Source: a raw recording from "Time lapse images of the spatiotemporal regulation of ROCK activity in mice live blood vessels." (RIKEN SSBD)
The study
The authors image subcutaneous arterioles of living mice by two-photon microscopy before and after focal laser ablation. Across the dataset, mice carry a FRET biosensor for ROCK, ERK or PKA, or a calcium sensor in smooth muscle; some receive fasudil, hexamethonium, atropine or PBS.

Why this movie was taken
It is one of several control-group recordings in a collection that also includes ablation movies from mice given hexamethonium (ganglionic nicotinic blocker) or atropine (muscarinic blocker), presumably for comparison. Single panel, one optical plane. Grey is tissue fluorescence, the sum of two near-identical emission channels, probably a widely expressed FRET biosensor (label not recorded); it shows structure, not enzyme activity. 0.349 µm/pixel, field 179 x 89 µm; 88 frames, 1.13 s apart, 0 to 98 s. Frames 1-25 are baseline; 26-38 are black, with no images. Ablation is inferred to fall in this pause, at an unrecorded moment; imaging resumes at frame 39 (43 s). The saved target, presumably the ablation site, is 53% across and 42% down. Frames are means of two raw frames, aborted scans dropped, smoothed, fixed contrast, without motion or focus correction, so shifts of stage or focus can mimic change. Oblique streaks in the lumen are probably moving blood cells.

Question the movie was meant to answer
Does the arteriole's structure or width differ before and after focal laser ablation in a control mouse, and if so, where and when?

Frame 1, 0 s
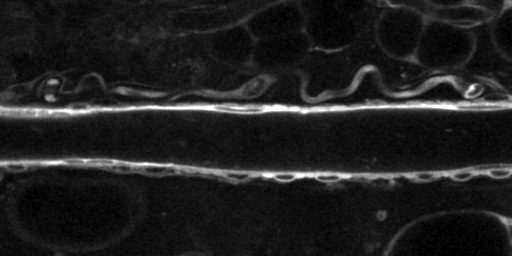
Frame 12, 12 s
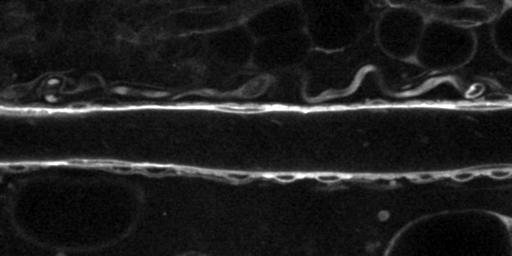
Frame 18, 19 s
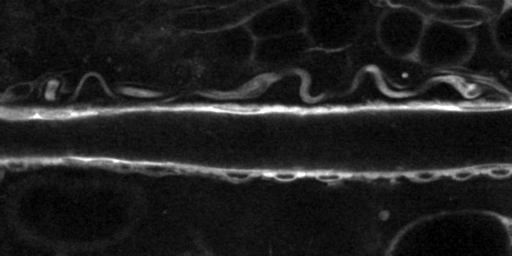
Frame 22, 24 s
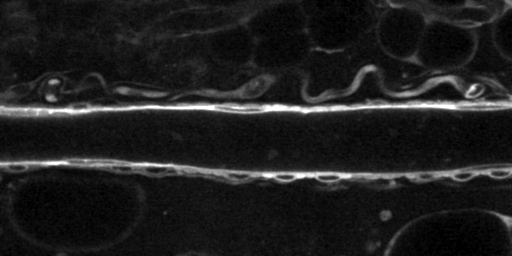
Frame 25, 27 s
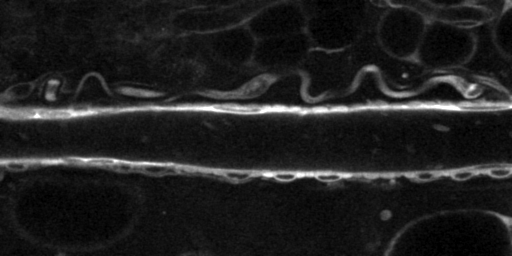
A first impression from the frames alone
A small interstitial body shuttles along the vessel with the constriction cycle, much farther than the wall moves. Seen: the body, about 3-4 µm across, creeps about 1-1.5 µm along the vessel axis during baseline. When imaging resumes it lies about 20 µm farther along the vessel and several µm nearer the wall. It reaches about 25 µm by 47-52 s, retreats slowly from 55 to 61 s, then jumps back about 12 µm between 61 and 64 s. It settles about 5 µm past its start and creeps forward again by about 4 µm from 89 to 98 s. The large adipocyte beside it barely moves, so this is not whole-tissue shift. Its main return comes after the local segment has reopened, at about the time the wound and narrower end open. Inference: it may be a free particle or cell in a perivascular fluid space or lymphatic, moved by fluid drawn in and expelled as the vessel changes volume. A sheared loose matrix is the alternative. In brain, arteriole calibre changes are known to move perivascular fluid; here the body could be an accidental tracer of it. Identity across the unimaged pause is assumed; the path from 43 s onward looks continuous in the sampled frames.

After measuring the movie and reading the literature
Loose particles slide beside a clamping, reopening artery
In one living mouse, a particle about 4 micrometres wide lying loose beside a small artery was found about 25 micrometres farther along after the artery clamped shut, and slid about 21 micrometres back, a few seconds late, as it reopened; what carried it was not tested.

The mechanism comes first because it is untested: nothing labels fluid, matrix or lymphatics, and there is one body, one cycle and one vessel. In the five other movies opened, none offered a comparable particle (0 of 5).

What is seen is solid. A round body about 4 um wide lies loose between the arteriole's muscle and a large fat cell, tracked in 75 of 75 imaged frames. Before ablation it creeps at 0.05 um/s. After the pause, with the vessel nearly closed, it lies 19 um farther along and soon 25 um. As the vessel reopens it slides 21.5 um back at up to 5.1 um/s, about 4 s behind the local wall, and stops about 5 um past its start. Most of the outward path was not imaged, so identity across the gap is assumed.

Processing cannot easily produce this. Averaging two raw frames explains the doubled body in the fastest frames, and dropped scans could shift timing slightly, but neither creates a 62-pixel slide. Fixed tissue moves under 0.2 um axially in constriction, 0.2-0.8 um late. Body position does correlate with the adipocyte edge, used as a focus gauge (r -0.58 baseline, -0.81 afterwards), but at -0.19 px per px this gives under 1 px.

A second, fainter particle moves 11 um the same way and reverses at frame 48-49, close to when the wall starts outward. The gap between wall and fat widens from 10.6 to 16.6 um. Fluid drawn in and expelled is therefore a reasonable reading, at about 50%.

Several measurements go against a simple version. A gap-volume model fits in 2 of 3 wall bands and fails in one, and plain lumen width correlates just as well. From frame 61 to 84 the gap narrows but the body moves forward, opposite to the model. The second particle travels mostly while the wall is almost still and the first body nearly stationary. Delayed flow through resistant matrix, a recoiling gel, or a nearby lymphatic could each account for this; one plane cannot tell.

The nearest paper opened is PMC6242982: microspheres beside brain arteries move with the wall. Dye flow around limb bundles is reported in PMC9624367. What remains new is direct tracking during one arteriolar spasm in subcutaneous tissue, in one animal. The source paper was not found. Beads, z-stacks and a lymphatic marker would decide it.

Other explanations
1. Loose matrix or gel sheared or recoiling with the wall, carrying embedded bodies: about 0.25. For: lagged return; a blurred body near x 372 sinks over frames 39-53 while the vessel is still constricted. Against: long axial path with little axial shift of fat and nerve; the two bodies move at different times. A graded, slow gel is not excluded. Axial motion of the muscle itself was not measured (detection failed).
2. Flow inside an unlabelled lymphatic or other slow vessel altered by the spasm: about 0.15. For: slow drift in baseline and late, unrelated to calibre. Against: no wall seen in averaged frames. One plane without a marker cannot exclude it.
3. Pressure or plasma from the laser wound: about 0.05 as main cause. The outward phase was not imaged.
4. Other or mixed causes: about 0.03.
5. Oblique fibre, stage or focus shift: about 0.02. Body stays round, and focus coupling is far too small. Against that dismissal: baseline x correlates with the adipocyte edge (r -0.58) and post-ablation x strongly so (r -0.81), but the slope accounts for under 1 px; the adipocyte itself is drawn in as the vessel closes.
Separate question: a different object before the pause, about 0.05; it would remove the 25 um figure but not the return.

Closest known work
NEAREST: PMC6242982 (opened at passages): injected microspheres tracked by two-photon in brain perivascular spaces; wall motion and fluid speed agree, with backflow. Same: particles beside an artery move with its wall. Left as new here: subcutaneous tissue, one large spasm and reopening, native particles; n = 1 vessel.
PMC9941497 (opened at passages): slow arteriole calibre changes in sleep are mirrored by perivascular-space size; flow modelled, not tracked; brain.
PMC9624367 (opened at passages): dye flow along perivascular and adventitial clearances around mouse limb bundles; far larger and faster (cm/s stated), no link to constriction in the passages returned.
PMC2964321 (opened at passages): testis vasomotion and interstitial fluid volume through filtration; no particle tracking.
PMC7441569 (abstract opening only): simulated arteriole dilation drives fluid exchange in brain.
Mestre et al. 2020, Science, seen only as a citation in PMC9150859: not opened, a lead only.

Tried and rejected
First tracker jumped to a fibre, frames 40-54. Lagged gap model: no gain in R2, although half-times and the right-hand lumen correlations favour a lag of 3-4 frames. Gap model on wall band 440-475: R2 -0.30, probably strand-contaminated. Gap model as proof of fluid: withdrawn, since simple lumen width correlates as well and the late motion has the wrong sign. Blob tracks in all movies: dominated by wall fragments and blood cells, no positive control, unused. Candidates in other movies: tethered or not clearly free. Muscle-ring axial positions: detection failed. Baseline link to calibre: r 0.32 only.

